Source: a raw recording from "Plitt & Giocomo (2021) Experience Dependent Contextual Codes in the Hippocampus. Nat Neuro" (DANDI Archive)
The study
The authors image hippocampal area CA1 through an implanted cannula while head-fixed mice run virtual linear tracks whose appearance is blended between two extremes (morph 0 and morph 1). They ask how prior experience bears on the way CA1 represents position and context. Rare morph mice trained largely on the extremes; frequent morph mice saw all morphs equally often.

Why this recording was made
It is one of many sessions, not chosen for its content; it may be uneventful. Awake male frequent morph mouse F3, CaMKII-cre, with AAV-FLEX-GCaMP6f in excitatory neurons (brighter when calcium rises); two-photon, pyramidal cell layer. Left: fluorescence. Right: same field, rise above each pixel's clip median divided by local noise; bright spots are active cells, fine speckle is noise. 140 frames, 0 to 44.95 s, about 0.32 s each (5 raw frames averaged, 2x2 binned, rigidly aligned, smoothed over neighbouring frames), so brief events are blurred. Scale not recorded. Laps (morph): 81 (0.25) to 1.0 s; 82 (0) 2.8-12.9 s; 83 (1) 14.8-26.3 s; 84 (0.5) 28.1-38.4 s; 85 (1) from 40.1 s. Rewards: 8.8, 21.7, 32.5 s. Licking: 5.6-10.0, 17.9-23.0, 30.8-33.7, 42.7-44.9 s.
Question: which cells become active, when, and does this relate to lap, track position, morph, reward or running?

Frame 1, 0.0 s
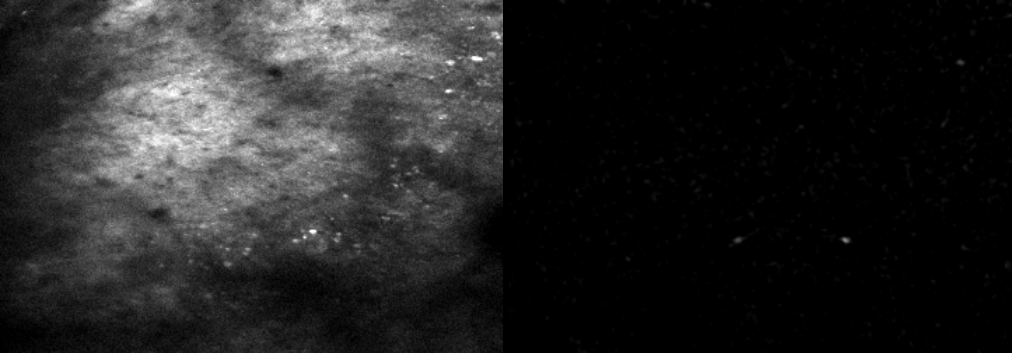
CA1 pyramidal cells, packed in a thin somatic layer, turn input from CA3 and entorhinal cortex into sparse firing. In other work, many fire only within a stretch of track (place cells), and some change rate or field location when the surroundings change (remapping). Spikes open voltage-gated calcium channels, and the calcium binds GCaMP6f. The sensor rises within a few hundred milliseconds at most and decays more slowly, so brightness trails spiking. The experiment asks whether cells treat intermediate morphs as separate contexts or as blends. This mouse saw all morphs equally often, and earlier work in this study ties such experience to more graded coding.

The population is now nearly silent, in the last second of lap 81 (morph 0.25), with no licking. Two compact sites in the lower half of the layer stand above their own medians, both among the small bright bodies there, with a fainter third near the bright bodies at the upper edge. They are probably pyramidal somata with calcium still raised, though one frame cannot show whether it is rising or decaying. The broad haze is probably neuropil and out-of-focus cells, and the steadily bright dots may simply hold more sensor or be unhealthy, so baseline brightness is not activity.

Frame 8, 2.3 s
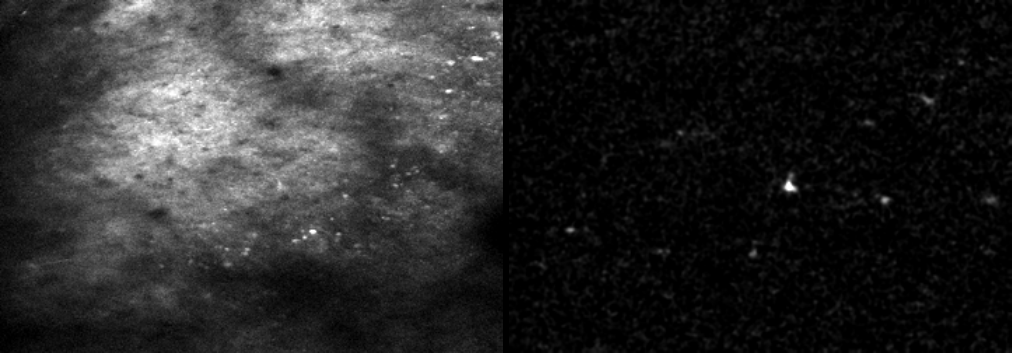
A few pyramidal cells fire one after another as lap 81 ends and the mouse keeps running through the gap before the next lap (averaging about 45, then 60 cm/s), with no licking or reward. The left of the two earlier sites was at the start of a rise: by 0.6 s its soma and a thin process are bright, it stays so through 1.6 s, then fades by 2.3 s, a fall consistent with calcium clearing after a burst ends. Its neighbour fades by about 1.6 s. An elongated site higher up and a cell near the field's edge come on by 1.3 s, and a central soma with a tapering process, probably a proximal dendrite, rises from 1.6 s and is still bright.

Onsets spread over more than a second, during fast running, argue against one synchronous, ripple-like burst. They could be end-of-track fields or responses to the lap ending; repetition on later laps should tell. The stronger speckle probably reflects a small overall brightness change, not widespread firing.

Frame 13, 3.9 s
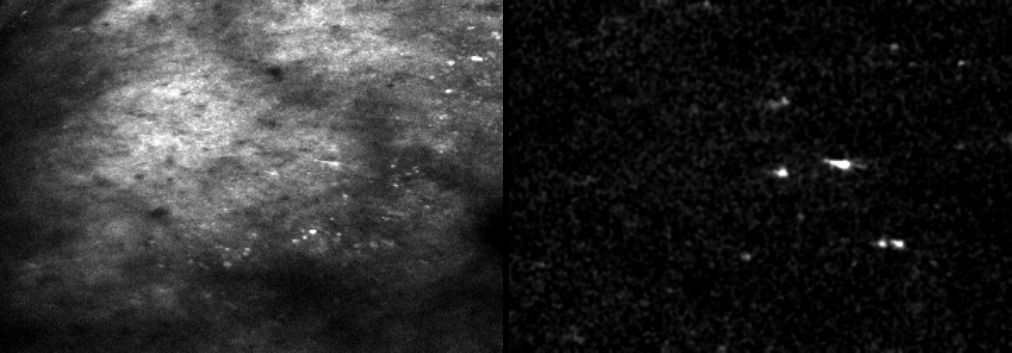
Active cells turn over as lap 82 (morph 0) begins at 2.8 s: one set falls silent and another starts firing. The central soma and its process dim from 2.6 s and are nearly gone by 3.2 s, as calcium clears. A small neighbour just below it rises at 2.9 s, peaks near 3.2 s and is almost gone by 3.9 s, so its burst was probably short.

Three further sites, barely detectable or absent at 3.2 s, climb together through 3.6 and 3.9 s: an elongated cell with processes at both ends, a compact soma beside it, and a close pair farther down in the layer. The calcium in the elongated cell's processes probably reflects spikes spreading back into dendrites lying in the imaging plane.

With no licking or reward yet, and the mouse already running at about 60 cm/s rather than setting off, these cells may have fields in the first 70 cm of track or respond to the scene appearing. Firing at the starts of laps 83 to 85 would favour position or lap onset; absence there might suggest morph preference, though a missed lap is also common.

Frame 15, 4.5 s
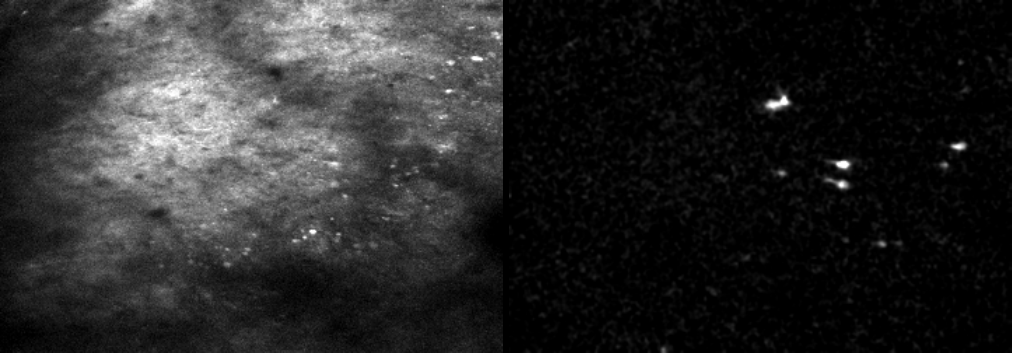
Activity passes to another group of pyramidal cells about 1.4 to 1.7 s into lap 82, still before licking or reward. The compact soma and the close pair are already losing calcium by 4.2 s and are faint by 4.5 s, so their bursts were probably brief. Within the pair, the right member starts brighter but fades first, which suggests two separate cells rather than one split by a shadow.

Meanwhile, an angled site higher in the layer goes from faint to bright by 4.2 s, and a soma with a tapering process just below the elongated cell and another near the field's edge both climb through 4.5 s. The elongated cell's soma stays bright while its processes dim, probably because thin dendrites, with more surface for their volume, clear calcium faster, though their weaker signal also sinks into noise sooner.

This staggered handover is what successive place fields would give as the mouse advances from about 70 to 105 cm. Time since lap onset could order the cells similarly; speed is unlikely to, as it holds near 60 to 64 cm/s. The neighbouring somata start at different times, so being close does not mean firing together.

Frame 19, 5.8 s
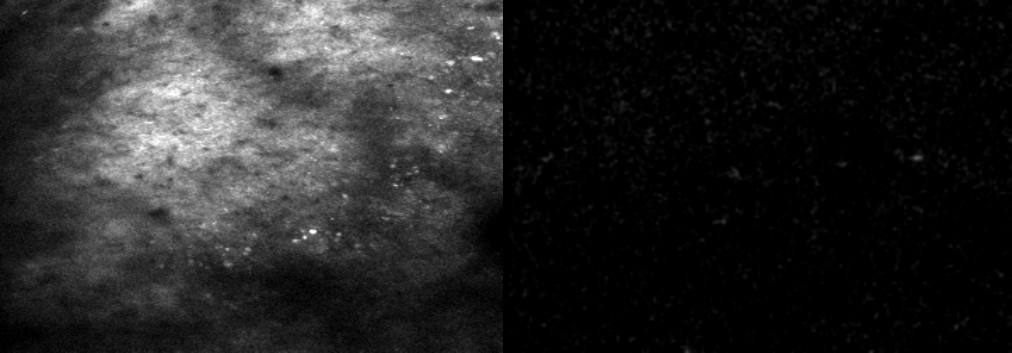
The early-lap group falls silent together, leaving CA1 nearly quiet as anticipatory licking begins at 5.6 s, about 3 s before reward. The angled site, the elongated cell, the soma below it and the edge cell rose at different times, yet all dim sharply between 4.9 and 5.2 s and are almost gone by 5.8 s, at a rate plausible for calcium clearing and GCaMP6f letting go once spiking stops.

Replacements are few and weak. A second cell beside the edge cell climbs until 4.9 s, then fades, while a site left of the elongated cell is clearest at 5.2 s and nearly gone by 5.8 s, when another faint site appears.

The decline starts before licking, so licking cannot have triggered it. Nor has the mouse stopped: it covers about 130 cm between 4 and 6 s, averaging 64 cm/s, so this quiet occurs at a run. Fine detail in the layer also stays equally sharp, which argues against a focus shift. The mouse has probably left several neighbouring place fields near 130 to 190 cm, with few cells in this field coding the next stretch.

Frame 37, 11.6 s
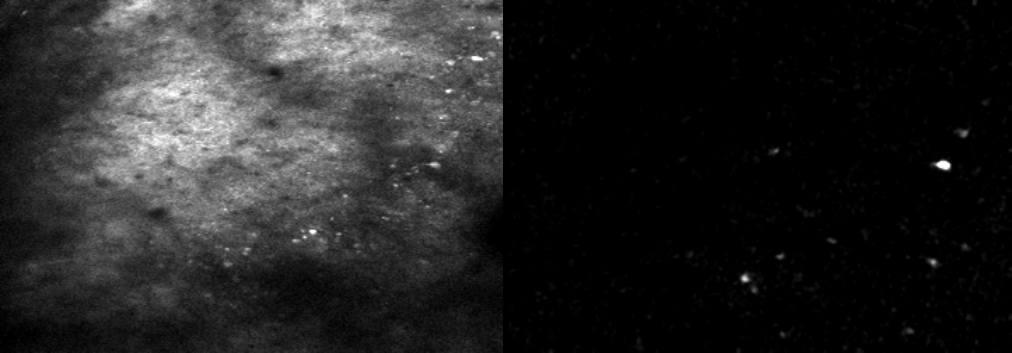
Pyramidal cells keep handing over activity through the reward approach, so the quiet at 5.8 s was brief and licking itself does not silence this field. By 6.8 s, the faint site seen at 5.8 s has become a bright compact soma. A cell on the far side of the field has calcium in both its soma and a long process, probably a dendrite lying in plane, with a weaker soma just below it. The process-bearing cell stays bright at 7.8 s while the compact soma goes dark and other cells appear.

Around reward (8.8 s) only a few weaker sites remain, and from 9.4 to 10.0 s, still during licking, almost none. No population surge accompanies reward. The mouse slows from about 47 to 11 cm/s as this happens, and slowing is a plausible cause: in other work CA1 place cells fire at under a third of their running rate when mice are held still in the field (PMC13400744).

From 10.3 s, as licking ends and the mouse speeds up to about 43 cm/s, a soma with a tapering process fires strongly. It is bright at 10.7 and 11.6 s, even in raw fluorescence, suggesting sustained bursting, and weaker cells join it. It is probably the second edge cell that fired more weakly at 4.9 s, so it has fired both near 125 cm and beyond about 340 cm. A late-track field, renewed running or a delayed reward response could each explain the stronger burst.

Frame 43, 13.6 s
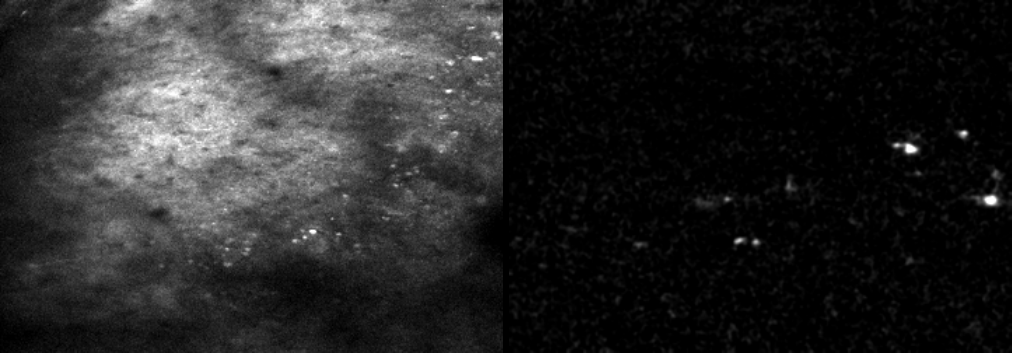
Pyramidal firing keeps passing from cell to cell through the end of lap 82, without licking and while the mouse runs at about 56 cm/s. The soma that dominated after reward fades from 12.0 s and is nearly gone by 12.9 s. The faint cell just above it surges by 12.0 s, filling its soma and several short processes with calcium, probably from a strong burst. The processes dim by 12.9 s, ahead of the soma, which is still fading now. A lower soma with a process brightens by 12.3 s and lasts over a second. It has the place and shape of the soma that fired at the end of lap 81, so the same cell has now fired near the track's end after laps of morph 0.25 and 0.

Around the lap end at 12.9 s, another set takes over. A cell at the field's edge starts at 12.6 s, and an elongated cell higher up starts at 12.9 s and is brightest now. The edge cell matches the one that came on just after lap 81; the elongated cell lies elsewhere and is a different one. So part of the end-of-lap firing recurs, across two neighbouring morphs. The edge cell's earlier start means the lap's end did not trigger it. Speckle returning between laps probably reflects a change in background light.

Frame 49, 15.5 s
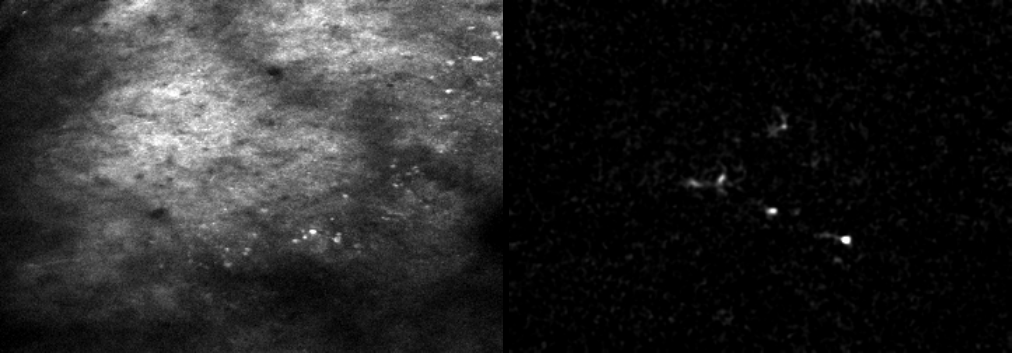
A between-lap pattern of pyramidal firing partly repeats, bridging laps 82 (morph 0) and 83 (morph 1, from 14.8 s), while the mouse runs at about 60 cm/s. The elongated cell and edge cell lose calcium from 14.2 s, while a central soma with a tapering process rises by 13.9 s and fades from 14.6 s, its process dimming first. This soma has the same place and shape as the central soma after lap 81 and peaks about 1.3 s after the lap ended in both gaps, so with the edge cell it is a true repeat. A compact soma then starts at 14.6 s and is brightest around 14.9 to 15.2 s, but it lies well to one side of the small neighbour that fired after lap 81, so that step is filled by a different cell.

Repetition without licking or reward favours coding of the between-lap stretch, or time within it. Both gaps followed laps of similar appearance (morph 0.25 and 0), so morph is not excluded. The compact soma's onset before the lap suggests lap start did not trigger it, though smoothing blurs this.

Early in lap 83, a lower soma with a process brightens strongly; it lies at the right-hand site seen when the clip began, at the end of lap 81. Two fainter cells with branching processes appear by 15.5 s, and neither lies where lap 82's early group fired.

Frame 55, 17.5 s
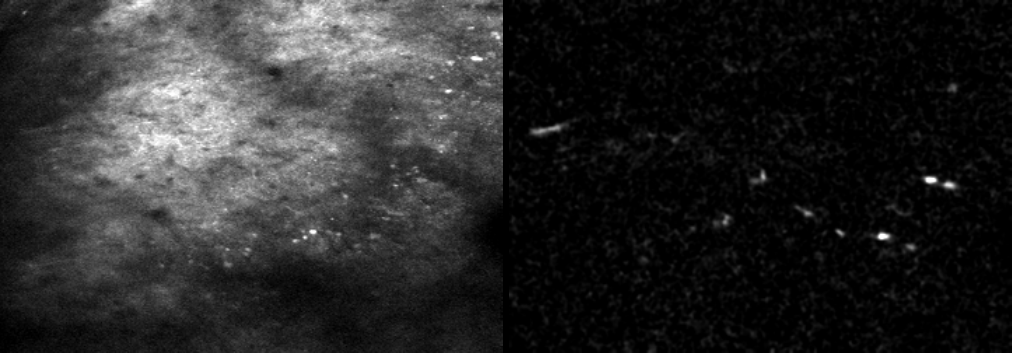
CA1 keeps handing activity from cell to cell 0.7 to 2.7 s into lap 83 (morph 1), before licking or reward and at a steady run near 60 cm/s. The lower soma stays bright through 16.2 s, its process dimming first, then fades as a neighbour to its side takes over from 16.2 s and remains active. The two branching cells and the small central soma lose calcium by 16.5 s, while a cell deep in the layer flashes briefly around 16.2 s. From 16.8 s, an elongated cell and a tapering streak across the field, probably an in-plane dendrite, join.

A cell near the field's edge appears by 16.5 s and its close neighbour follows at 17.1 s, both brightest now. Lap 82 (morph 0) also had an edge pair at this stage, but those cells sit elsewhere, and none of lap 82's early cells has fired strongly as the mouse crosses the same first 165 cm. CA1 has thus used a largely different set of cells on the two extreme morphs, as remapping would give, though cells also miss laps within one context, and one lap of each cannot tell these apart.

Several cells remain active 0.4 s before licking, so lap 82's pre-lick quiet has not recurred so far.

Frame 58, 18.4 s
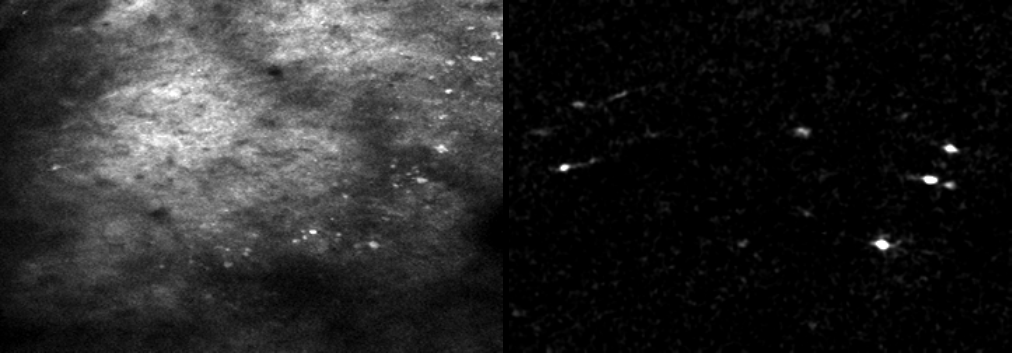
CA1 swaps in new cells across lick onset (17.9 s) without falling quiet, so the pause before licking in lap 82 was not a fixed part of reward approach. The left cell of the edge pair keeps firing strongly, with calcium in a short process, while its neighbour peaks around 17.8 to 18.1 s and then fades. A third soma just above them appears by 18.1 s and is bright now.

The lower soma dims by 17.8 s, and a separate cell directly beneath it surges by 18.1 s, filling short processes on both sides. The elongated cell and the far-side streak fade. Another far-side soma and its process brighten from 17.8 s, joined now by a second soma near a long, thin process.

These onsets bracket licking, so lick-related firing is possible, but lap 82's lick onset brought little activity. The two far-side cells match the pair active at 6.5 to 7.8 s: the lower soma peaked near 225 cm in lap 82 and near 215 cm here, and the long process lit between about 215 and 290 cm on both. Recurrence at a similar place in laps of opposite morph is what place fields shared between contexts would give, although both laps also reach this place at a similar time and during early licking.

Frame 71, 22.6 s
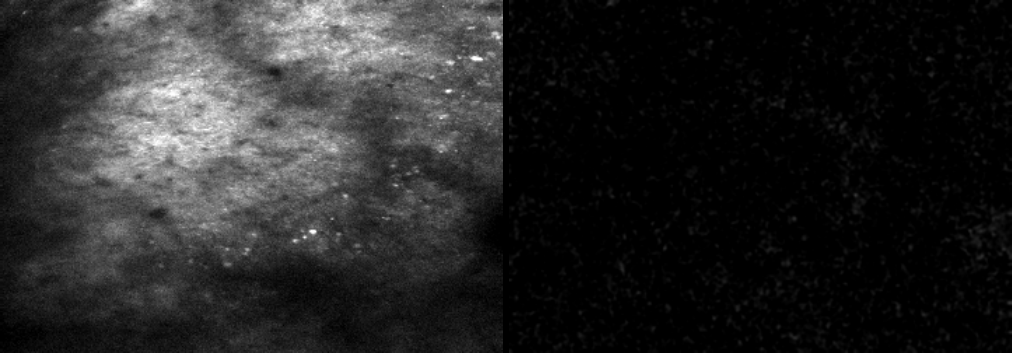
Pyramidal cells drop out one by one during licking, leaving this part of CA1 nearly silent about 0.9 s after reward (21.7 s). The far-side cells are dim by 19.1 s, while the upper edge soma is still strong. The lower cell loses its process calcium first, then fades through 19.7 s. The left edge cell outlasts them all: its process stays bright at 19.7 s, only its soma remains at 20.7 s, and it is nearly dark by 21.3 s. Its roughly four seconds of activity suggest repeated spiking, and they coincide with slowing from about 58 to 36 and then 17 cm/s, so the mouse probably lingered in its field.

Replacements are weak. A faint elongated central site appears by 21.3 s, before reward, and a compact one below it by 22.0 s; both are gone by 22.6 s.

Lap 82 (morph 0) also went quiet around reward, so the lull recurs across opposite morphs. In both laps the mouse had slowed to below 20 cm/s, and here the quiet sets in before reward arrives, which points to slowing or stopping in one place rather than to reward delivery. The staggered fading and unchanged bright bodies argue against a focus shift.

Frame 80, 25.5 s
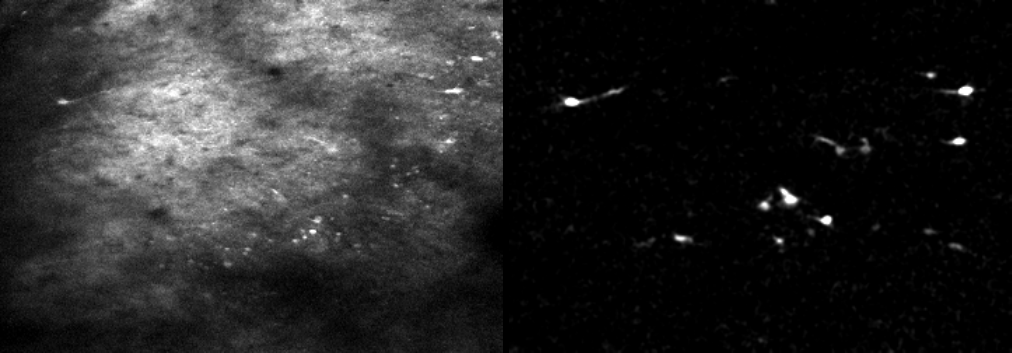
CA1 breaks out of its reward-period lull with the largest near-synchronous recruitment so far, about 2 s after licking stops at 23.0 s and just before lap 83 ends. One edge cell and its short process brighten first, by 23.3 s. Its soma stays bright through 23.9 s, then fades. By 24.6 s only a few faint sites show; by 25.2 s a far-side soma and its long process, two strong edge somata and a central cluster are all bright. Two more central somata, one with a curved process, join by 25.5 s. The far-side and edge cells stand out even in raw fluorescence, suggesting strong bursts.

Lap 82 (morph 0) also revived after licking, but more sequentially. The mouse has gone from about 11 to 57 cm/s and is covering the last stretch of track, from about 375 to 410 cm, as these cells light up. Crowded late-track fields or the return to running are therefore the likelier causes. A ripple-like burst is less likely, because ripples belong mainly to stillness, and the continued recruitment hints at more than one brief event.

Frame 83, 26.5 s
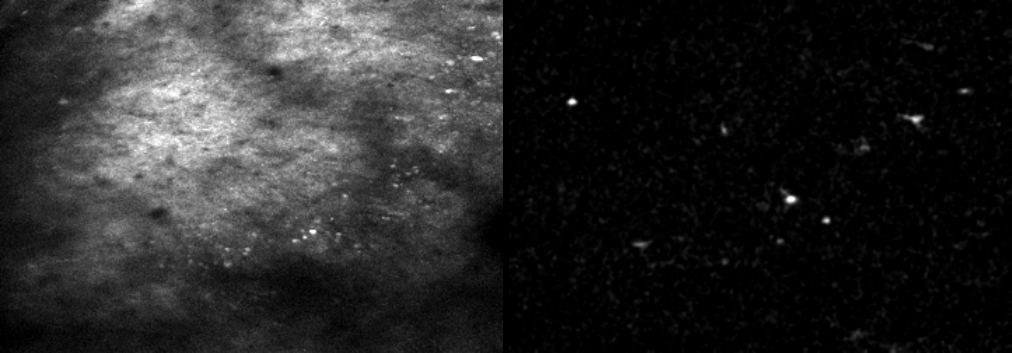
The late-lap ensemble stops firing nearly together as lap 83 ends (26.3 s), and little replaces it yet. One edge soma fades by 25.9 s and another is faint by 26.2 s. The far-side soma and the central somata outlast them, losing calcium from their processes before their cell bodies. One central cell is late: its soma and curved process peak around 25.9 s, then nearly vanish by 26.5 s. An elongated deeper cell also rises late, by 25.9 s.

Several signals fall before 26.3 s, so the lap's end did not trigger the shutdown. The mouse keeps running at about 58 cm/s throughout, so the shutdown is not slowing, and a rest-time ripple event is unlikely. Clustered onsets, late risers and a shared end fit a crowd of end-of-track fields being entered and left within about a second.

By 26.5 s, a cell near the edge fills its soma and branching processes, and a faint small site appears centrally. This edge cell is not the one that fired after laps 81 and 82, and the end-of-lap soma of those laps stays dark, so the earlier end-of-lap pattern is not recurring so far after this morph 1 lap.

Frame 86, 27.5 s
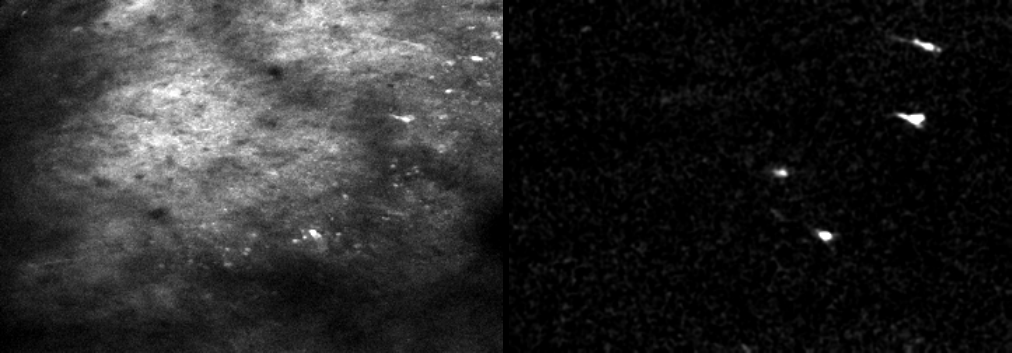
A new group of pyramidal cells fires between laps 83 (morph 1) and 84 (morph 0.5), in place of the set that filled the two previous gaps, while the leftovers of the late-lap ensemble lose their calcium by 27.2 s. The edge cell and an elongated cell above it surge by 26.8 s, filling their somata and processes, and both stay bright through 27.5 s. The edge cell also stands out in raw fluorescence, which points to repeated spiking rather than one short burst. A central soma then switches on at 27.5 s, about 1.2 s after the lap ended.

The order resembles the earlier gaps, but the cells do not. Both bright cells lie away from the edge and elongated cells seen before, and the central soma lies beside the earlier one, at the place of the compact soma that fired early in lap 82. The cells that did repeat after laps 81 and 82, an edge cell and a central soma with a tapering process, are silent. Those gaps followed similar morphs (0.25 and 0) and this one follows morph 1, so between-lap firing may carry the context just left; lap-to-lap dropout is an equally good explanation on one gap.

The mouse runs at about 58 cm/s without licking or reward. A compact soma among the small bright bodies lower in the layer also rises from 27.2 s.

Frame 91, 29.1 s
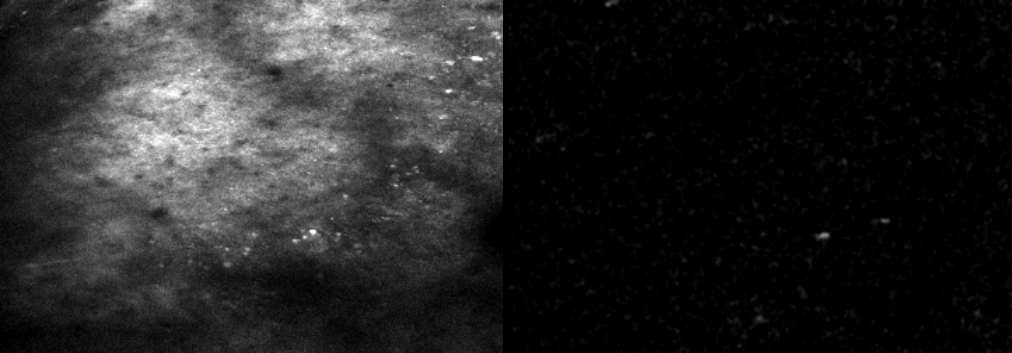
The between-lap group lets go without successors, and CA1 is almost silent 1 s into lap 84 (morph 0.5), with no licking or reward. The elongated cell and the edge cell lose calcium from 27.8 s, the edge cell's process going before its soma, and both are nearly gone by 28.5 s. The central soma peaks at about 27.8 to 28.1 s, then almost vanishes by 28.8 s. It stays compact, with no tapering process even at its peak, as expected of a different cell from the central soma of the first two gaps, which never fires here.

The compact soma among the small bright bodies outlasts the others, bright through 28.8 s and faint now. Its firing spans the lap start, so that start did not trigger it.

Laps 82 and 83 had more active cells at this stage. Slower running does not explain the lull, since the mouse averages about 64 cm/s, as fast as in lap 82. Morph 0.5 could, but so could ordinary lap-to-lap variability among the few cells visible here.

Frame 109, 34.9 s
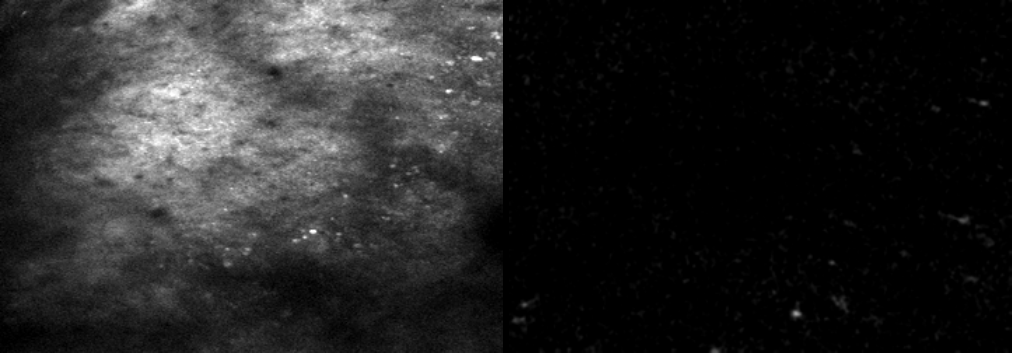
CA1 recovers from its early-lap 84 quiet, then falls nearly silent again around reward, so morph 0.5 does not suppress this field throughout the lap. By 30.1 s, before licking, one soma with a tapering process fires strongly enough to stand out in raw fluorescence; by 31.0 s its calcium has cleared. It is the elongated cell of lap 82: it was active from about 45 to 125 cm there and from about 100 to 140 cm here, but silent in lap 83. That fits a place field kept at morphs 0 and 0.5 and absent at morph 1, on one lap each. Just after lick onset (30.8 s), a soma with a long process, several compact somata and far-side cells are active. The long process was already faintly raised at 30.1 s, so licking did not start that cell's activity. The lower far-side soma peaks near 190 cm, its third lap of firing around 190 to 225 cm.

By 32.0 s only a few weak sites remain, mostly new or on the far side. A single corner soma rises at about 32.3 s, peaks by 32.7 s and fades over the next second or so. It starts too close to reward (32.5 s) for smoothing to show which came first, and nothing comparable was seen after earlier rewards.

The lull around reward now recurs across morphs 0, 1 and 0.5, and each time the mouse is slow, here about 5 cm/s, which favours a behavioural cause. By 34.9 s, 1.2 s after licking stops, scattered edge and lower cells rise only weakly, although the mouse is already running at about 51 cm/s.

